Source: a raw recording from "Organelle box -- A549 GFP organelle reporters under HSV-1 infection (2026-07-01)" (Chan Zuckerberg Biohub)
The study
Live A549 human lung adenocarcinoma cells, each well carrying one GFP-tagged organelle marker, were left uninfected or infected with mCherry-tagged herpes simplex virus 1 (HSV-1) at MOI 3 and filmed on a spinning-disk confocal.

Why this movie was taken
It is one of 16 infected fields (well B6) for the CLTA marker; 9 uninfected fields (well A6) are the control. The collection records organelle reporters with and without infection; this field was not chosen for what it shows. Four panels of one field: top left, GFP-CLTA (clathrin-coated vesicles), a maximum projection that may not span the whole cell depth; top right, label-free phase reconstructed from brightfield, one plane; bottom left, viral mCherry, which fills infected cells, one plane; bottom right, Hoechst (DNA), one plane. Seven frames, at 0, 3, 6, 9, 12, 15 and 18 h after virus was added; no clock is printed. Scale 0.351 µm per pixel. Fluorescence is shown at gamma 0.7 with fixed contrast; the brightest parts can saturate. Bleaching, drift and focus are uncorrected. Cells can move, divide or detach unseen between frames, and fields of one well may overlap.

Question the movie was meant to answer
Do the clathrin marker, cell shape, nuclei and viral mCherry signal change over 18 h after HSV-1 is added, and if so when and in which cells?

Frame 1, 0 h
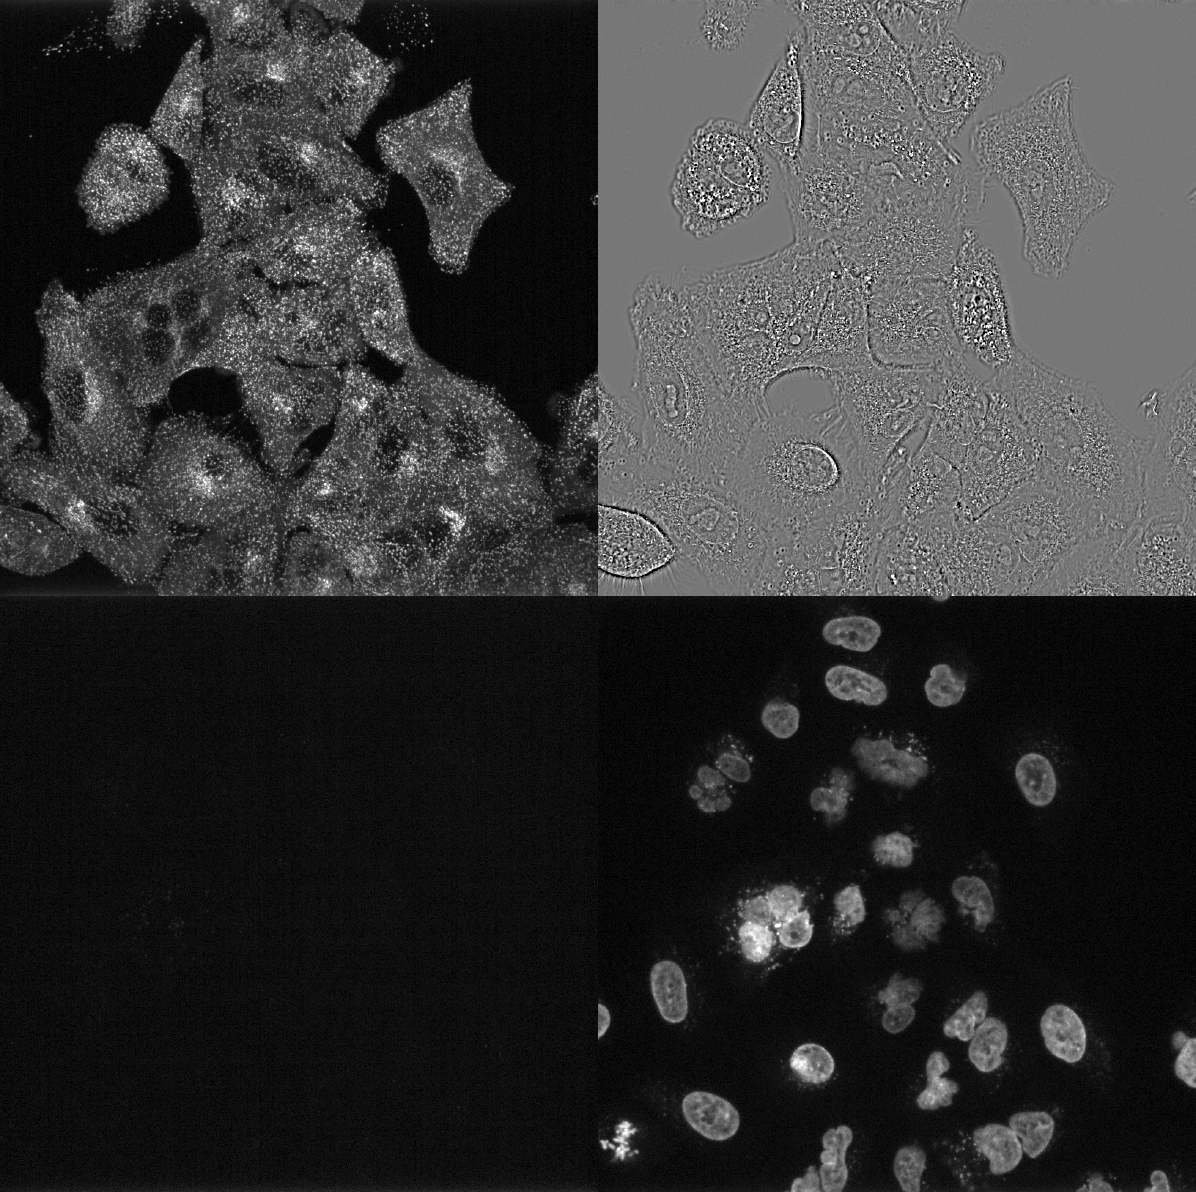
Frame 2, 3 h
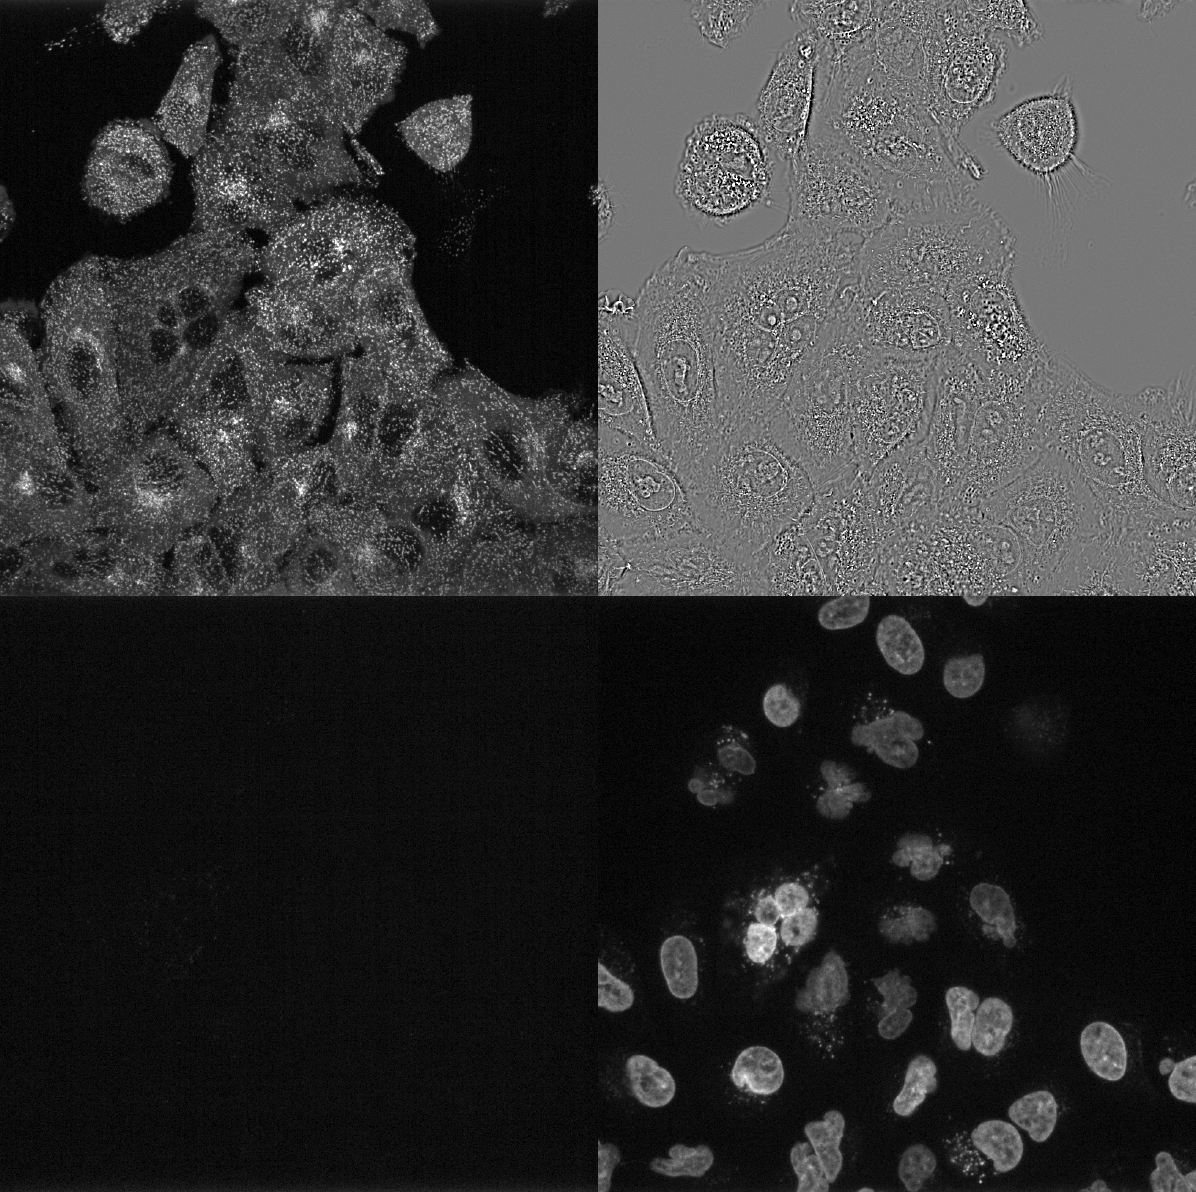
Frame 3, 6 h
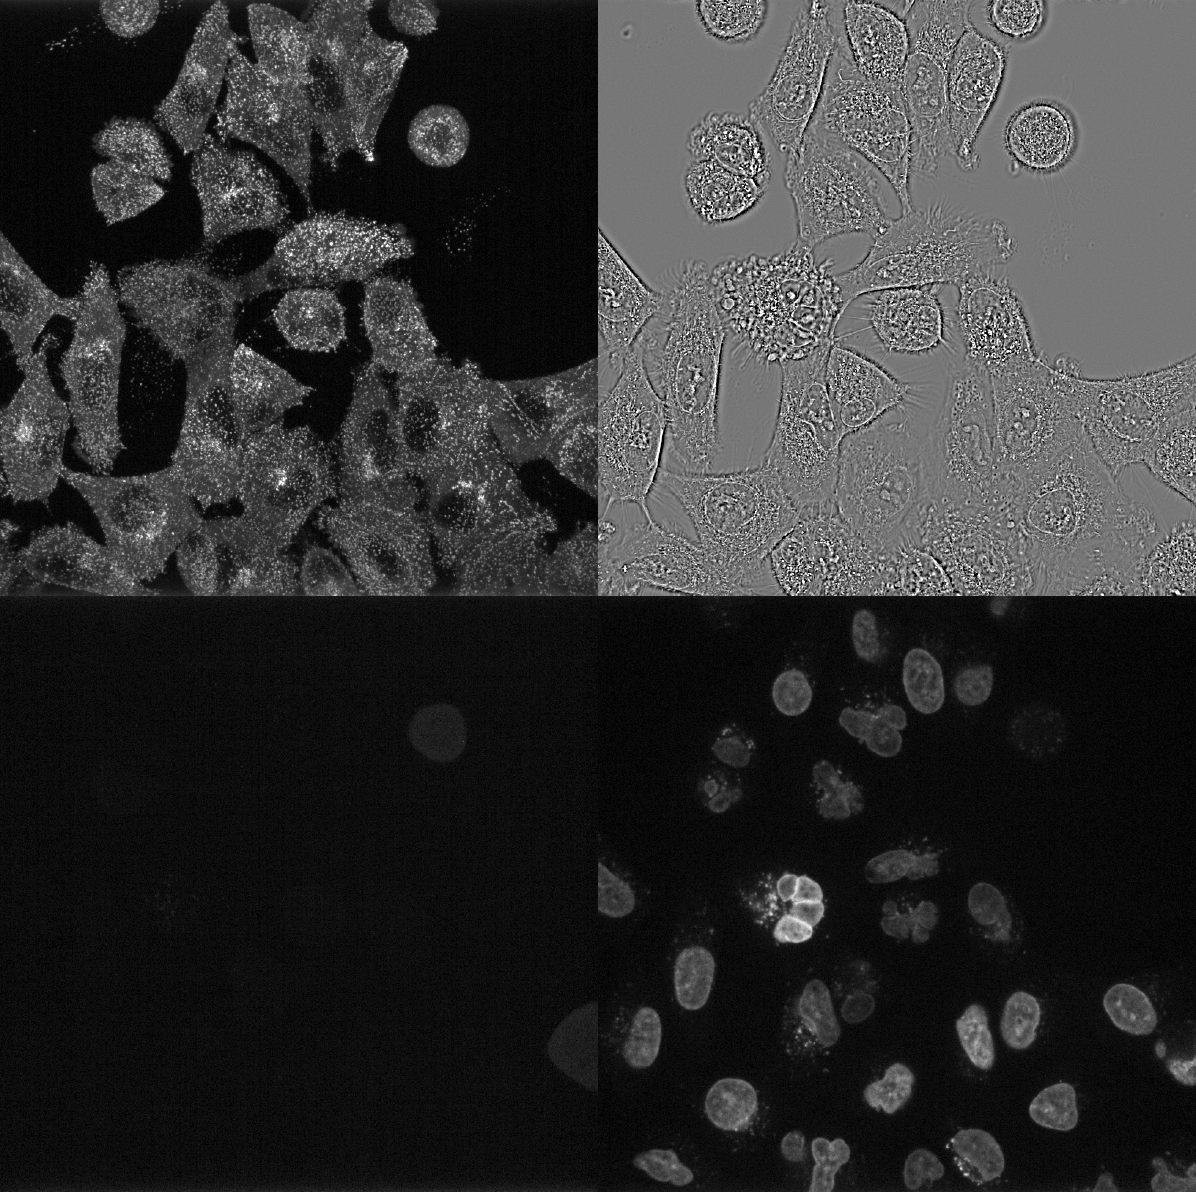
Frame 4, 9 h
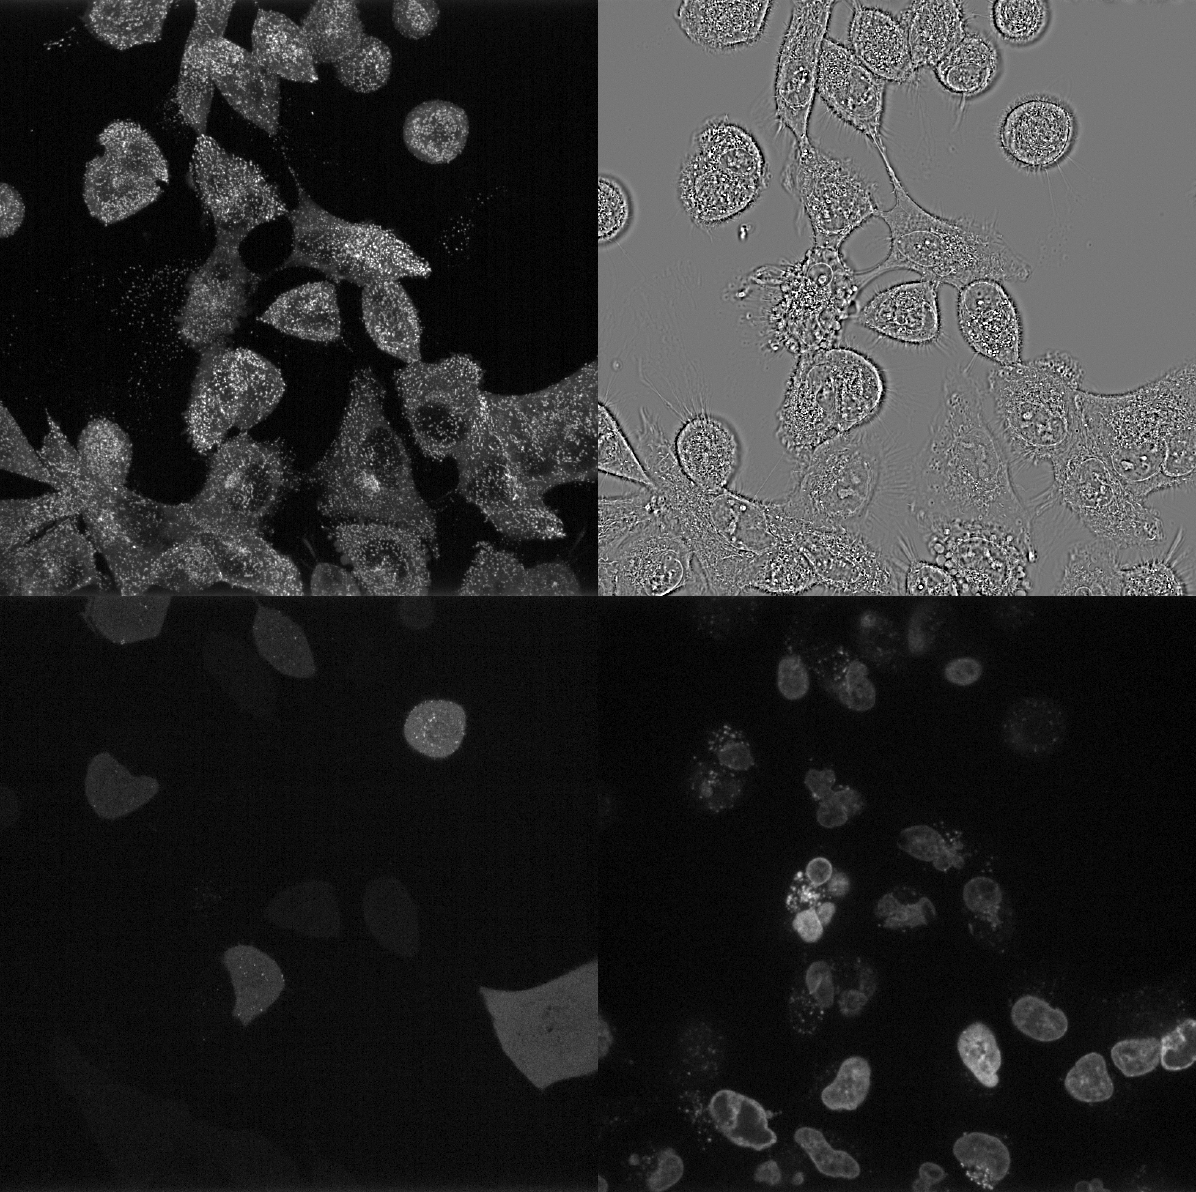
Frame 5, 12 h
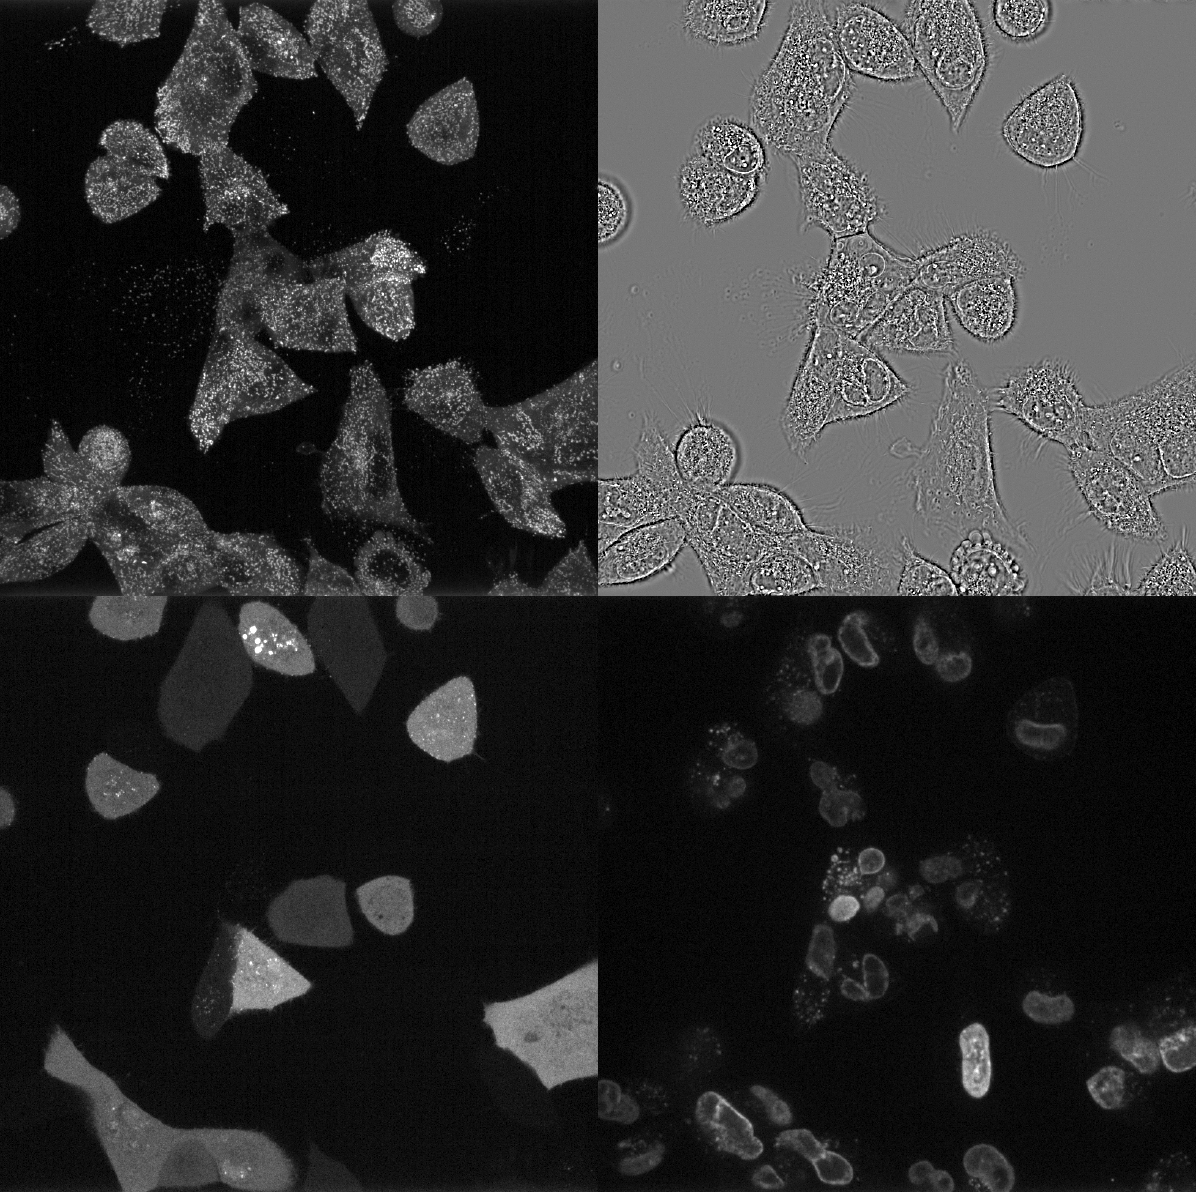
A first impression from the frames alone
CLTA puncta stay on the substrate for hours after cells leave, and one patch predates infection. Seen: GFP-CLTA puncta mark ground that cells have left. One patch is present at 0 h and still visible at 18 h, so infection is not needed to make them and they can last at least 18 h. Known: endocytic clathrin coats normally turn over within minutes and need cytosol, whereas long-lived flat clathrin plaques can sit on integrin αvβ5 adhesions. Inference: retracting cells may tear off plaque-bearing membrane, so heavy contraction after infection would leave more of it behind. That would be a clathrin-containing migration or retraction footprint, possibly carrying viral material late in infection.

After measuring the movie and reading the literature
Contracting cells leave durable clathrin dots behind
When lung cancer cells in three filmed fields of a virus-treated well pulled back, they often left clathrin-tagged dots fixed to the dish, some still visible 15 hours or more later; whether the dots are intact clathrin coats or are fully cut off from the cell was not tested.

The tests that would settle what these dots are could not be run on this film: clathrin heavy chain, AP2 and αvβ5 staining, a membrane dye for tethers, and FRAP. What follows is seen unless marked inferred.

In three fields of one virus-treated well, contracting A549 cells leave GFP-CLTA dots on the bare dish. Positive spots far outnumber negative ones in the main movie, concentrate on ground that cells once covered, and shift with the field, so they are not camera pattern. A maximum projection and fixed display can change brightness but would not place dots only where cells had been. Release is patchy: 9 of 25 newly vacated patches in main carry five or more dots. The 0 h patch is visible to 18 h, with about 10 of 16 testable dots matched. Durability varies: one main cohort keeps its brightness for 15 h, another halves, and one in B_6_11 fades in about 6 h. The steady cohort includes a patch that retraction fibres still reach.

Three uninfected fields give 19 dots on an eighth as much vacated ground, too little to claim an infection effect. Two cells that left clear footprints showed no clear viral mCherry beforehand.

Dots often overlie spots present under the cell 3-9 h earlier: 11 of 14 overlapping comparisons beat every displaced control, 7 of 7 in main but 1 of 3 in B_6_11. All B_6_9 comparisons cross weakly registered steps. Ordinary coated pits turn over in minutes (established knowledge), so stable structures are a fair inference. That the cell selectively leaves its stable coats is not shown, because cells that stayed may simply move more, and the projection cannot place the earlier spots on the lower surface.

Phase adds retraction fibres and ring-like beads on the same ground. A quarter to two fifths of main dots sit on a dark phase spot, yet most phase spots have no dot. Some of the material may therefore be migrasome-like or still tethered. Viral cargo has no support.

The nearest known work opened is durable β5-integrin tracks left by fibroblasts (PMC10431708). Two papers cut against a simple plaque-tearing story: retraction fibres had hardly any AP2 (PMC10920918), and reticular adhesions disappear as cells migrate (PMC10225744). What is left as new is clathrin light chain deposited by the departing cell and visible for hours. I read it as a new case of a known kind. Contracting uninfected cells, stained for AP2 and αvβ5 with a membrane dye, would decide it.

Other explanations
(a) Migrasome-like vesicles on retraction fibres carrying CLTA, about 20%. For: beads at and beyond fibre ends, some GFP-positive; in B_6_11 and B_6_9 27-52% of puncta sit on a phase spot, chance 8-17%. Against: most puncta have none, only 2-25% of phase spots have GFP, and the mean phase profile is dark-centred in main but bright-centred in several other frames. Can coexist with the main reading.
(b) Thin processes still joined to the cell, about 20%. For: visible fibres run to the 3 h patch as late as 18 h, and that patch is in the cohort that kept its brightness. Against: many puncta in the multinucleate-cell patch lie beyond visible fibres. Sub-resolution tethers are not excluded.
(c) GFP debris without a coat, or footprints already lying under the cell, about 10%. GFP alone cannot test this; pre-existing footprints would also pass the earlier-position test.
(d) Camera pattern or substrate fluorescence: rejected.
(e) Viral cargo: unsupported. mCherry at puncta is about local background, e.g. 14.21 against 14.04 in main at 18 h; the larger B_6_9 difference (16.33 against 14.95) may be haze from nearby cells. One plane of a cell-filling label cannot reveal single virions.
(f) Infection-specific release: not shown. The multinucleate cell and the cell that left by 15 h show no clear cell-filling mCherry just before leaving. The 0 h patch argues against need for infection, but comes from a well that had already received virus.

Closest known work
Nearest, opened: PMC10431708: fibroblasts leave membranous tracks from retraction fibres, anchored by β5-integrin and stable for days; cancer-cell clathrin structures grip the tracks. Same: durable footprints. Differs: the clathrin belongs to the cell that follows. What is left as new: CLTA-GFP itself deposited by the departing cell and seen for hours.
PMC10920918 (opened): αvβ5 retraction fibres break off as footprints; they had hardly any AP2. Differs: little endocytic coat in the fibres, which speaks against simple plaque-bearing fibres.
PMC10225744 (opened): reticular adhesions form at flat clathrin lattices and disappear as cells turn migratory. Differs: loss, not deposition; against the reader's mechanism in migrating cells.
PMC2731173 (opened): long-lived clathrin plaques on the adherent surface of living cells, lifetimes in minutes in the passages read.
PMC11473597 and PMC12510583 (opened): migrasomes form on retraction fibres; HSV-2 among other viruses is linked to them. Clathrin cargo not mentioned in the passages read.
PMC13522860 (opened): clathrin plaque review; no left-behind coats in the passages returned.
PMC10436035 (HSV-2 migrasomes): could not be opened.

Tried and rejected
Fixed-pattern signal: rejected by shared drift and spot sign. Phase-correlation registration was unreliable and replaced by spot-pair voting. Low-vote steps remain: B_6_9 before 12 h (0-3 votes) and B_6_11 before 6 h (0-2 votes); B_6_9 results that cross them are kept but flagged. An intensity-contrast version of the earlier-position test was strong in main but z was only 0.8-2.8 in several B_6_11 and B_6_9 comparisons; it was replaced with coincidence fractions. mCherry and Hoechst excess: none consistent. Infected against uninfected release: too little vacated ground. Control vacated patches were not separated into migration and cell rounding.

